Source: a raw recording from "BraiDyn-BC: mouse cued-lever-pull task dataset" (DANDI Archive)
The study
A shared collection pairing wide-field cortical calcium imaging with behaviour in mice learning, over 15 sessions, to pull a lever after a tone for water. The same mice were also filmed at rest and, later, under anaesthesia with sensory stimuli. It was made to relate cortex-wide activity to movement and learning.

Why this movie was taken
An awake resting recording before the first training day; no tones or rewards, lever free to pull. Head-fixed female VG1-GC#54 (VGluT1-Cre::Ai162, 108 days). GCaMP6s in excitatory neurons reports population calcium, not single cells, through intact skull. Olfactory bulbs top, visual cortex bottom, left hemisphere left. Left panel: blue-excited fluorescence, fixed contrast, gamma 0.8. Right: blue minus violet dF/F against each pixel's 25th percentile in the clip, -6.1% (black) to +30.5% (white); some blood-flow signal remains on vessels. One 59.4 s excerpt, 199 frames, 0.3 s each (9 raw frames averaged), so faster events blur. Scale not recorded. Lever-pull bouts: 5.8-5.9, 22.0, 28.4, 30.1-40.5, 43.1-44.2, 46.2-47.6, 49.8-51.8, 56.2-57.6 s; lick-sensor contacts at largely the same times. Load-sensor movement (1 = session average): mostly 0.2-1.6 before 28 s, with 2.7 at 12-14 s and 2.3 at 22-24 s; 1.1-3.9 afterwards.

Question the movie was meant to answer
Where and when does dorsal cortex activity change in an untrained resting mouse, and does it relate to spontaneous movement, lever pulling or licking?

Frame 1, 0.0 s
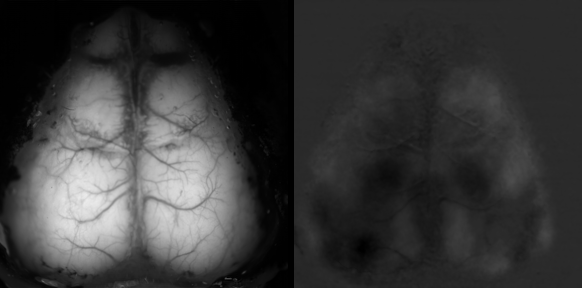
This is the dorsal cortex of an awake, untrained mouse. Its excitatory neurons carry GCaMP6s, which brightens as calcium enters active cells, so each point pools spiking and synaptically driven calcium from many cell bodies and processes, weighted toward the upper layers. Frontal motor areas lie behind the olfactory bulbs, somatosensory cortex lies to the side and behind them, retrosplenial cortex flanks the midline and visual cortex sits at the back. Callosal connections and shared thalamic and neuromodulatory input usually make the hemispheres fluctuate together, and in other mice spontaneous movement recruits much of this sheet. With no tones or rewards, the recording asks whether activity here follows self-generated movement, lever pulls or licks.

The cortex begins quiet: most of it sits near its own low baseline, with no pull under way. Activity is modestly raised in right frontal cortex, right lateral cortex and paired strips beside the posterior midline, probably retrosplenial or medial visual cortex, stronger on the right. Paired patches, probably hindlimb or trunk somatosensory cortex, and a spot in left posterior, likely visual, cortex fall below baseline, suggesting less excitatory drive there. The bright raw fluorescence mainly reflects indicator expression and illumination, while thin lines along vessels are residual blood signal.

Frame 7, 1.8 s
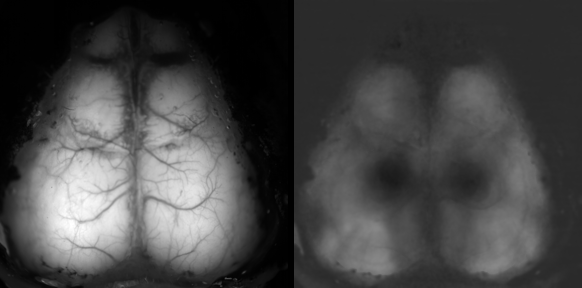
The cortex passes through a brief lull and then a fast, bilateral burst of excitation. Over the first 0.6-0.9 s calcium drains from much of the sheet, most deeply in visual cortex and especially on the left, while lateral, probably face or whisker somatosensory, cortex stays relatively active. Small visual foci begin to recover at 1.2 s, and by 1.5 s frontal, lateral and visual cortex rise together, climbing further by 1.8 s to roughly 10% above baseline in visual cortex.

This near-synchronous onset suggests shared thalamic, callosal or neuromodulatory drive rather than a slow wave crossing the cortex, although 0.3 s averaging could hide a faster sequence. The paired patches, probably hindlimb or trunk cortex, stay near or below baseline, so the recruitment is selective and not a global brightness or blood-flow change. With no pull recorded and movement low (0.3 of the session average), neither lever action nor gross body movement easily explains it; unmeasured whisking or an arousal shift could.

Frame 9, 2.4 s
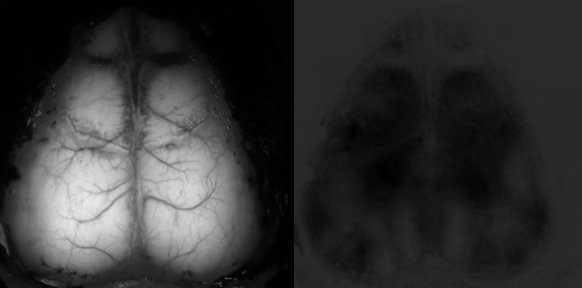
The burst ends as abruptly as it began: excitatory firing probably drops across both hemispheres, and within 0.6 s most of the dorsal cortex goes from clearly active to a few percent below baseline. At 2.1 s, frontal, right lateral and posterior visual cortex keep a fading remnant. By 2.4 s that is nearly gone, leaving only the posterior midline strips and right lateral cortex closer to baseline. GCaMP6s decays slowly, so such a fast fall suggests that firing was cut sharply, although imperfect correction for blood-volume changes could deepen the undershoot.

The paired, probably hindlimb or trunk, patches also sink, so they share the withdrawal of drive despite missing most of the burst. Lull, burst and lull within about 2 s resemble the slow, shared fluctuations of quiet wakefulness in other mice, probably ended by falling thalamic or recurrent input and cortical inhibition. No pull occurs, so lever action does not explain this cycle.

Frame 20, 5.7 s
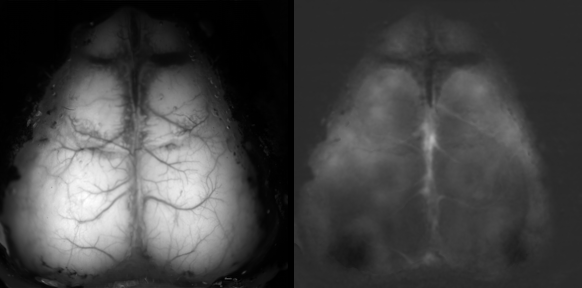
The cortex stays in its lull for almost three seconds, then excitatory activity rises across both hemispheres as the mouse first pulls the lever. During the lull the silence is patchy: the paired posterior midline strips and a right visual focus rise briefly at 3.0 s, and small left visual foci follow at 3.6-4.2 s. By 4.5 s, matching frontal, probably motor, spots and lateral, probably face or forelimb somatosensory, cortex recover slightly, while visual cortex sinks lower by 5.1 s.

At 5.7 s frontal and lateral cortex reach roughly 7-10% above baseline, and the formerly quiet hindlimb or trunk patches rise too, but visual foci stay low. This pattern fits motor output plus sensory feedback better than the earlier burst did. The pull (5.8-5.9 s) and licking fall too close to this averaged frame to separate command from feedback or arousal. The still brighter midline follows the sagittal sinus, so blood or brain motion, not neurons, probably dominates there and may inflate the wider rise.

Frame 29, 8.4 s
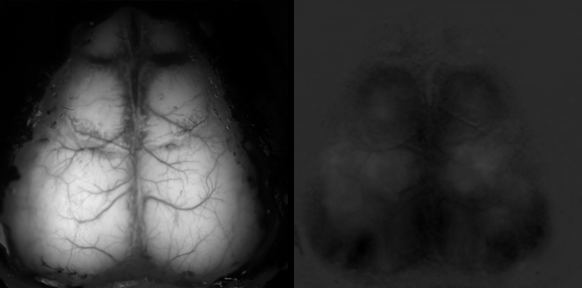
Excitation moves from the areas active around the pull into the paired, probably hindlimb or trunk somatosensory, patches, then collapses. Frontal and lateral cortex keep strengthening after the pull and peak at 6.3 s, when probable forelimb cortex is higher on the left (about 19%) than on the right (13%), as expected if the right paw moved the lever. By 6.6 s the patches dominate at about 21-22% above baseline on both sides. Their later peak suggests body-sensory feedback from a postural adjustment or hindlimb movement, although lingering arousal could contribute. The bright midline line is gone by then, so its vascular or motion source cannot explain the patches, which probably are neuronal.

Frontal cortex is near baseline by 7.2 s, while the patches fade over more than a second. The same indicator falls faster in front, so the patches probably keep firing longer. The olfactory bulbs stay raised to 7.2 s, perhaps reflecting sniffing after the pull, and foci at the edges of visual cortex persist to 7.8 s. By 8.4 s only weak somatosensory activity remains; frontal, retrosplenial and visual cortex lie below baseline, an undershoot that delayed blood-volume changes may deepen.

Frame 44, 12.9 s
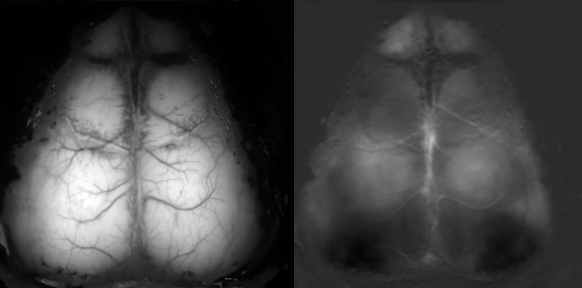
Two contrasting cortical patterns follow each other here: a visual burst without recorded lever action, then a somatosensory response during movement. The hindlimb or trunk patches briefly revive at 9.0-9.3 s and shrink to small foci by 9.9 s. At 10.5 s visual cortex jumps to roughly 10% above baseline on both sides, at first more strongly on the right and weaker at its centre, while the patches sit near baseline. The burst holds to 10.8 s, collapses by 11.4 s, and most of the cortex is silent by 12.0 s. Movement is low (0.3), so like the 1.8 s burst it is probably an internally generated fluctuation.

By 12.9 s the pattern reverses: the patches, lateral cortex and olfactory bulbs are active while visual cortex stays suppressed. Load-sensor movement is high (2.7) but no pull occurs, which strengthens the view that the patches follow body movement, not lever action itself. Bulb activity, already rising at 12.0 s, may reflect sniffing or arousal. The midline sinus and vessels brighten again, so blood or brain motion probably inflates part of this rise.

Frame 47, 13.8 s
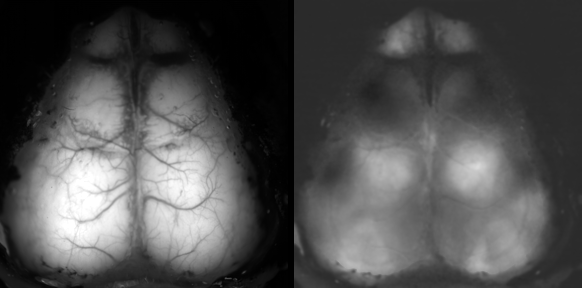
The hindlimb or trunk somatosensory patches keep strengthening through the movement period, and visual cortex abruptly joins them. The patches reach roughly 19% above baseline on the left and 24% on the right, while the sinus signal falls from 11% to 4% by 13.2 s and only partly returns, so their rise is probably neuronal. Their stronger right side may reflect an asymmetric posture or left-limb movement. Visual cortex is still suppressed at 13.2 s, but reaches about 7% at 13.5 s and 15% at 13.8 s on both sides, which suggests release from inhibition or arousal-related drive. In other mice, visual cortex is transiently activated as spontaneous locomotion begins (PMC10592480), and arousal depolarises primary visual cortex before hyperpolarising it (PMC5883328).

Visual and somatosensory activity can therefore overlap, although visual cortex joins almost a second after the patches. Lateral frontal cortex and a left lateral, probably whisker or face, area meanwhile fall back towards baseline, so excitation is not global. The olfactory bulbs stay active, and no pull occurs, again favouring body movement or arousal over lever action.

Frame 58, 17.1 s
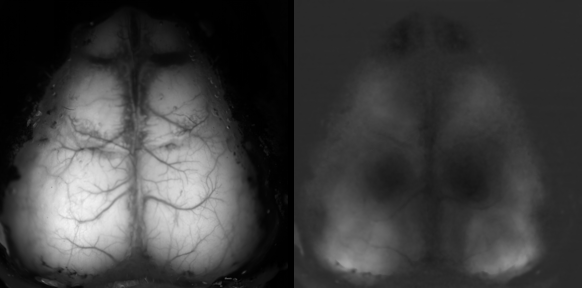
Excitation shifts from the hindlimb or trunk patches to visual cortex, which stays strongly active for about two seconds after the movement peak. The patches fade steadily from 14.4 s, as expected if body-sensory feedback wanes once the 12-14 s movement ends, and sink below baseline by 17.1 s. Visual cortex instead intensifies, reaching the top of the display range (about 30%) on both sides at 15.0-15.9 s, most strongly in its posterior-lateral parts, before falling to roughly 10%.

This burst is larger and longer than those at 1.8 and 10.8 s, so it probably needs sustained firing, perhaps from lingering arousal or an eye movement; neither was measured. Retrosplenial cortex responds only weakly. The olfactory bulbs fade by 15.6 s and then undershoot, while frontal and lateral areas, suppressed on both sides at 14.4 s, recover slightly. No pull occurs. Dark vessels suggest a blood-flow or motion residue, but the visual response spreads well beyond them.

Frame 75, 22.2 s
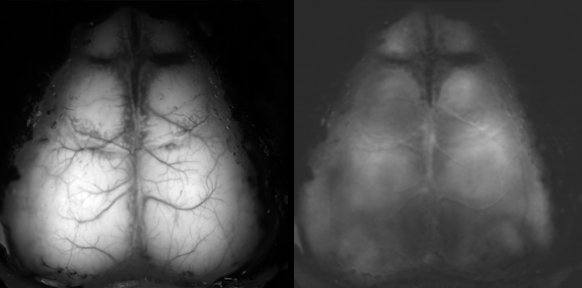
Excitation passes from a deep lull to lateral frontal cortex, then to body areas and much of the dorsal sheet around the second lever pull. The visual burst is almost gone by 17.4-18.0 s, when lateral and left somatosensory cortex fall below baseline, suggesting lost excitatory drive. At 19.5 s the olfactory bulbs, hindlimb or trunk patches and visual foci rise weakly, then the bulbs and patches fade by 20.4 s.

Lateral frontal, probably motor, cortex switches on at both sides by 21.0 s, about 1 s before the recorded pull, while neighbouring somatosensory cortex stays low. This order suits movement preparation, but by 21.6 s the patches are already rising to about 5% and a left visual focus reaches 12%, both before the pull. An early postural movement is therefore at least as likely. By 22.2 s activity spans medial frontal and somatosensory cortex, strongest on the right, as expected if sensory feedback and arousal join motor output, while the visual focus is fading. The bright sinus and vessels show that blood or brain motion probably inflates this rise.

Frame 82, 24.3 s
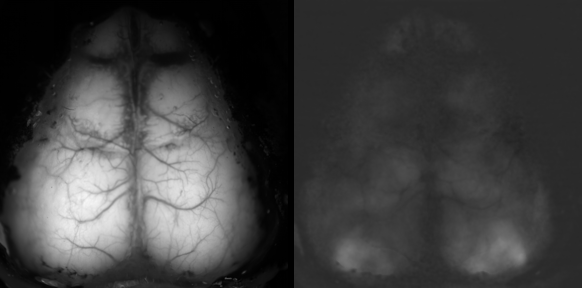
After the second pull, excitation shifts backward from frontal and forelimb-side areas to the hindlimb or trunk patches and finally to visual cortex. Right medial frontal and right lateral, probably forelimb somatosensory, cortex peak at 22.5 s, the latter near 23% against 15% on the left. If the right paw worked the lever, as in this mouse's later training, the stronger right side points to another limb or to posture; vessel and sinus signals still inflate this peak.

The patches peak at 23.1 s, at about 18% on the left and 22% on the right. By 23.4 s the vascular traces have largely gone, yet the patches hold 15-18% and the olfactory bulbs are bright, so this activity is probably neuronal. It fits continuing body feedback and perhaps sniffing during the 22-24 s movement. Both fade by 24.3 s, while posterior-lateral visual cortex, led by a right focus at 23.7 s, reaches roughly 12%.

Patches before visual cortex resembles the 13-17 s order, but a left visual focus had already fired before this pull. Visual cortex therefore need not wait for movement, and staggered area-specific drive seems likelier than one spreading wave.

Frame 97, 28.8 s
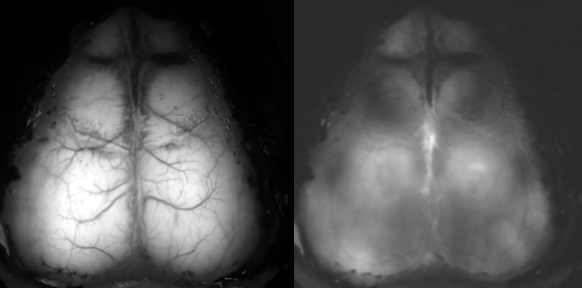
The cortex swings from a quiet pattern, with lateral frontal areas active and the hindlimb or trunk patches silent, to the reverse around the third pull. Lateral frontal cortex is raised on both sides from 25.2 s and peaks near 12% at 26.7 s, while the patches lie slightly below baseline (about -4% left, -2% right), suggesting modest withdrawal of body-sensory drive. Visual cortex briefly loses its symmetry, with the right side at 13% and the left at 4% at 26.7 s, so shared drive does not fully lock the hemispheres. By 27.3 s frontal activity has faded and the left visual side has recovered.

The patches stir at 27.9 s, before the 28.4 s pull, and by 28.2 s, as movement increases, they are active, the right more strongly, with lateral frontal cortex at baseline. By 28.8 s excitation covers most of the posterior sheet and the bulbs; the bright sinus again warns of blood or motion inflation.

Frontal activity that ends more than a second before the pull weakens my movement-preparation reading at 21.3 s. In other mice anterior lateral frontal cortex fluctuates most at rest and calms before locomotion (PMC10592480), so it may instead mark a quiet state.

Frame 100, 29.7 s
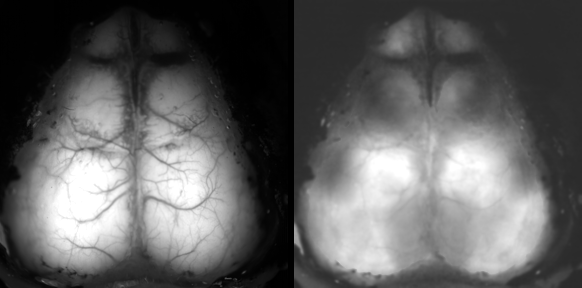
The paired hindlimb or trunk somatosensory patches build the strongest activity they have shown so far, and visual cortex grows with them. Over 0.9 s the patches climb on both sides from about 20% to the top of the display range (about 30%). Visual cortex starts from posterior-lateral foci, already 18% on the left at 28.8 s, and spreads into a broad rise of about 25% on the left and 23% on the right by 29.7 s. The sinus signal drops from 17% to 11% by 29.4 s while the patches keep growing, and raw fluorescence brightens over the same areas, so this rise is probably neuronal calcium.

Excitation remains selective: lateral frontal and far-lateral, probably face, cortex stay at only 5-8%, medial frontal cortex reaches 9%, and posterior midline areas lag. Strong body-sensory feedback plus arousal fits the increased movement after 28 s. The build-up falls between the 28.4 s pull and the long bout starting at 30.1 s, so it could reflect either aftermath or a preparatory posture change. The overlap here shows that patches-then-visual is not a fixed sequence.

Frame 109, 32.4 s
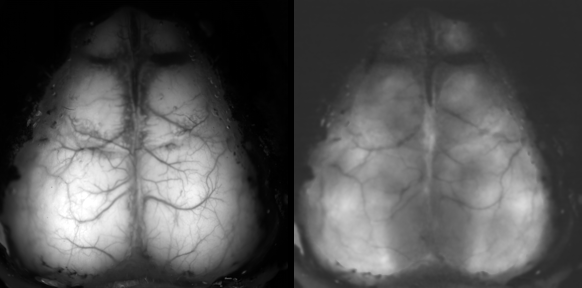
Somatosensory excitation spreads sideways as the long pull-and-lick bout begins: the hindlimb or trunk patches step down while more lateral cortex strengthens. The patches fall from about 30% to 21% on the left and 17% on the right by 30.6 s, just after the bout starts at 30.1 s, then hold at about 15-21% until 31.8 s. Sustained lever action therefore does not maintain their peak, which fits a preceding postural movement better, but they do not fall silent. Probable forelimb cortex and a second pair of foci further back, probably whisker cortex, reach 23-29% on both sides at 31.2-31.5 s, as expected from paw and facial feedback, though motor drive could contribute.

Lateral frontal cortex climbs from about 5% to 12%, so its activity does not simply mark a quiet state, as I suggested at 28.8 s. Visual cortex dips at 30.6 s, then rebounds to about 20% while posterior midline cortex stays near 10%, so arousal cannot be acting uniformly.

By 32.4 s most areas are fading although pulling continues, suggesting adaptation or reduced drive. Darkening vessels signal growing blood-flow residue. The left bulb's one-sided dip, from 30.6 to about 32 s, is probably optical or vascular.

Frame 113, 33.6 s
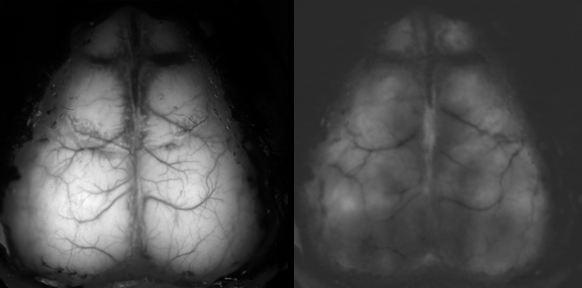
Visual cortex loses its drive quickly, while frontal and lateral somatosensory activity declines more slowly as the mouse keeps pulling and licking. Visual cortex falls from about 20% to 6% by 33.0 s, and the posterior midline stays low. At 33.3 s right visual cortex rebounds to about 11% against 6% on the left, then fades by 33.6 s, so local or one-sided input can add to the shared drive that usually couples the hemispheres.

A matching pair of lateral foci, probably whisker cortex or its border with higher visual areas, remains the strongest cortical site, at about 15% on both sides until 33.3 s and 13% left against 11% right at 33.6 s. Whisker or facial movement could sustain it, but neither was measured. Probable forelimb cortex (about 10%) stays modestly active, and the hindlimb or trunk patches have fallen to 5-8%. The left bulb regains signal by 33.0 s. Vessels are darkest now and blue fluorescence itself is close to baseline over much of the cortex, so part of this residual activity rests on the blood-flow correction. Blood volume cannot easily explain the brief right visual rebound.

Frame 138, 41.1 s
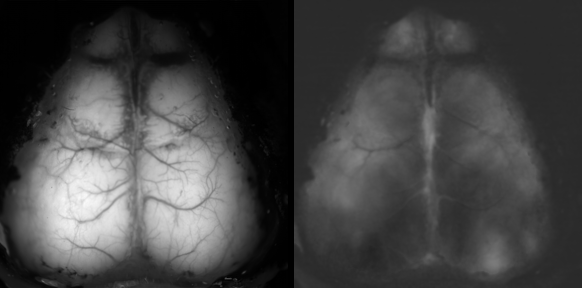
Visual cortex switches on and off repeatedly while the mouse keeps pulling, so its excitation is not tied to continuous lever action. At 34.8 s both sides reach roughly 20% above baseline, strongest posterior-laterally. By 36.9-37.2 s much of it is at or below baseline, and a second strong burst at 39.9 s is clearly larger on the right (about 20% against 12%). Licking may matter more than pulling: visual cortex sinks during pauses in licking (36.9-37.5 and 39.0-39.3 s) and revives as contacts resume (38.1 and 39.9 s), though it also dips at 35.4 s while licking continues. After the bout ends at 40.5 s, a compact right posterior focus holds about 10% while left visual cortex is quiet again.

The hindlimb or trunk patches stay low and flat (2-8%), so the visual bursts do not need the patch phase suggested at 24.3 s. Lateral frontal and probable forelimb cortex reach 12-17% at 35.7-36.6 s and weaken by 39 s, which suggests adaptation or gentler movement; forelimb cortex, mainly the left, recovers to about 14% at 40.5-40.8 s, as the bout ends. Vascular contrast fades after 34 s, and blood flow cannot easily explain such regional swings.

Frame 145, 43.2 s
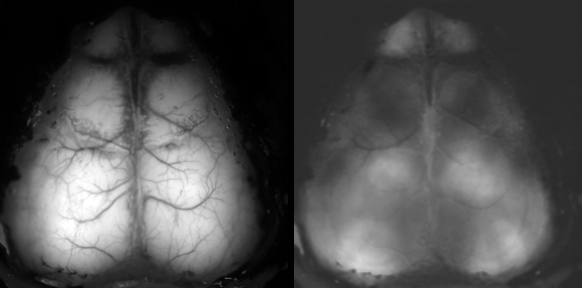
The cortex sinks into a lull between lever bouts, then the hindlimb or trunk patches and visual cortex fire up together around the next pull. Lateral somatosensory cortex and the right posterior focus lose activity by 41.7 s. Matching foci then light up at the far posterior-lateral edges, at about 10% left and 7% right from 42.0 to 42.6 s, in probable auditory or neighbouring association cortex. Self-made sound or shared internal drive could excite them, but sound was not measured.

Left visual cortex stirs by 42.6 s, just before the 43.1 s pull, with the patches barely above baseline. At 42.9 s both patches and both visual cortices rise abruptly, reaching roughly 15-20% by 43.2 s, with the left visual side highest. The sinus signal stays at 7-8% as they rise, so blood or motion is an unlikely main source. Lateral frontal cortex stays near 4%, without a rise before the pull.

The main rise straddles the pull too closely to separate postural preparation, feedback and arousal. As at 29.7 s, the patches do not need to precede visual cortex. The bulbs also brighten, perhaps with sniffing.

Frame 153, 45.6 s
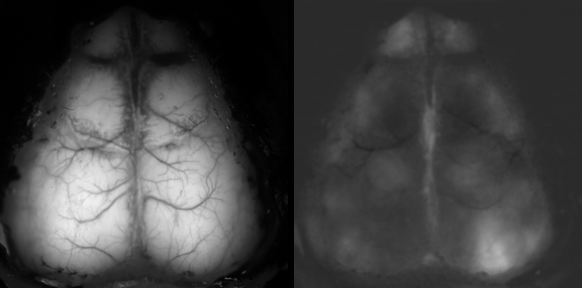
The burst around the pull spreads, then breaks up: lateral somatosensory cortex joins as the bout ends (44.2 s), and most areas fall quiet by 45.3 s, leaving one strong right visual focus. Lateral, probably forelimb and face, areas are broadly active on both sides at 44.1-44.4 s, as paw and mouth feedback would predict. The hindlimb or trunk patches peak earlier and decline gradually to about 5% above baseline.

Left visual cortex leads until 43.5 s, but the right is ahead from 44.1 s and still holds nearly 20% at 45.6 s, against about 5% on the left. The right side also outlasted the left at 41.1 s, so local recurrent firing or one-sided input probably sustains it after shared drive fades; an eye movement is possible but unmeasured.

The bulbs stay active at 45.6 s, but lateral frontal cortex is declining, from about 7% at 45.0 s to 5%, as the 46.2 s pull approaches, which does not suggest preparation. The sinus dims only slightly, from 10% to 7%, so it stands out as the cortex falls and does not simply track neuronal activity.

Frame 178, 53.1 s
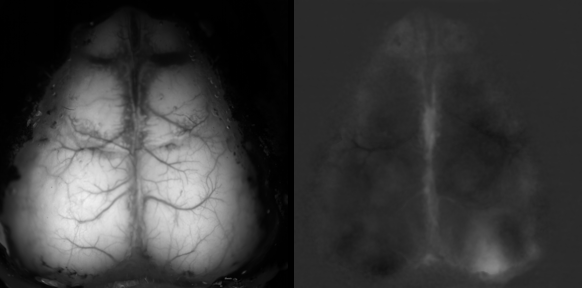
Excitation sweeps the cortex around each of two lever bouts, but recruits different areas each time. During the first (46.2-47.6 s), lateral somatosensory cortex, the hindlimb or trunk patches and the bulbs are active together by 46.8 s, as expected from combined paw, mouth and body feedback, then fade by 48.6 s. At 49.2 s lateral frontal bands and paired visual foci stand out, but only because the rest is quiet: frontal activity has been near 4-5% for a second and falls to 2% as the pull approaches, so it does not suggest preparation.

The second bout (49.8-51.8 s) is led by visual cortex, which rises on both sides at 49.5 s, before the pull, together with a small patch response. It peaks near 19% on the left and 13% on the right at 49.8-50.1 s. Lateral somatosensory cortex builds through 51.0 s. By 51.9 s visual cortex is silenced, most deeply on the left, while frontal and somatosensory cortex stay active around a compact left, probably forelimb, focus (14% against 7% on the right).

By 53.1 s most areas lie near baseline, yet the right visual focus has re-emerged. Since it was quiet at 51.9 s, fresh one-sided drive fits better here than the sustained local firing I favoured at 45.6 s.

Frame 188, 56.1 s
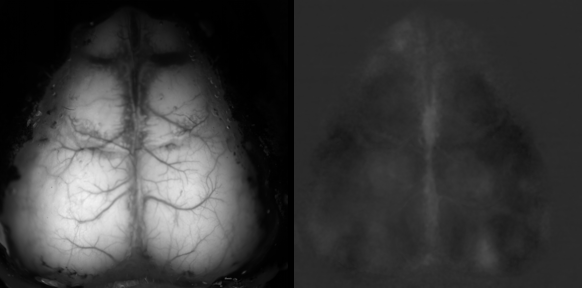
Visual cortex fires in a brief, strong bilateral burst between lever bouts, then the hemispheres uncouple and quieten at different times. At 53.7 s the right side reaches roughly 25%, the left about 15%, and retrosplenial cortex joins weakly, while lateral frontal and somatosensory areas fall slightly below baseline; the right has halved by 54.0 s. Shared arousal-related drive acting on top of the existing right focus could explain this. Paired vessel edges suggest slight brain motion, perhaps from a body movement, but the broad visual rise is probably neuronal.

At 54.6 s the left hindlimb or trunk patch and the bulbs rise modestly, and the left visual side overtakes the right. By 55.2 s only the left holds about 10%, so no fixed right-sided bias governs which side persists; hemisphere-specific input or recurrent activity may shift between them.

Most cortex is quiet by 55.5 s, and a weak right focus returns by 56.1 s. Lateral frontal cortex stays at or just below baseline up to the 56.2 s pull, further evidence against a regular frontal lead.

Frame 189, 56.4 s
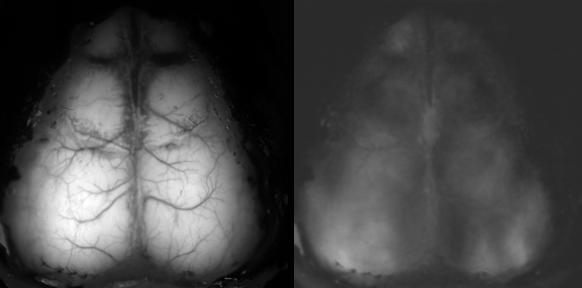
Excitation surges through the posterior cortex on both sides within one 0.3 s step as the mouse pulls again (56.2 s). Visual cortex rises from near baseline to roughly 15%, broadly on the left but mainly posterior-laterally on the right, where the weak earlier focus is overtaken by a more lateral one. The left side was quiet just before, so the surge does not simply grow out of that right focus; shared arousal-related drive reaching both hemispheres fits better.

The hindlimb or trunk patches climb with it, to about 9% on the left and 5% on the right, and neighbouring lateral somatosensory cortex to roughly 5-9%, as expected from body and paw feedback. Lateral frontal cortex only recovers to 1-2% above baseline, so this pull again lacks a frontal lead, although brief motor firing could be missed. The midline sinus hardly brightens with the cortex, arguing against a purely vascular rise. The left posterior margin brightens too, as it did in earlier visual bursts, so scattered light from active cortex may explain it, with slight motion possible.

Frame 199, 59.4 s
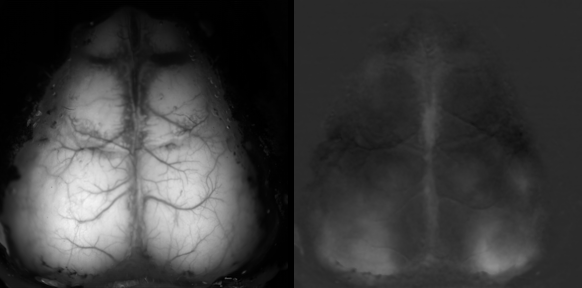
Excitation around the last pull peaks in visual cortex, spreads more evenly over the sheet and then collapses as the bout ends, before visual cortex fires again on its own. Posterior-lateral visual cortex reaches about 26% on the left and 20% on the right at 57.0 s, while the hindlimb or trunk patches and lateral somatosensory cortex rise to roughly 10%, as body and paw feedback would predict. By 57.9 s the visual peak has fallen, but frontal cortex and the bulbs are slightly more active, so frontal activity follows pull onset here and fits ongoing movement or arousal better than preparation.

Most areas are quiet by 58.8 s, although some sinus signal persists, so a shared vascular change does not explain the collapse. At 59.4 s visual cortex rebounds, to about 14% on the right but less on the left, while frontal and lateral areas sink slightly below baseline. No pull is recorded, but movement is above average (1.6), so a body or eye movement could drive it as well as an internal fluctuation. Across the clip, probable forelimb and mouth cortex and the bulbs follow movement most closely, the patches somewhat less, and visual bursts only loosely.

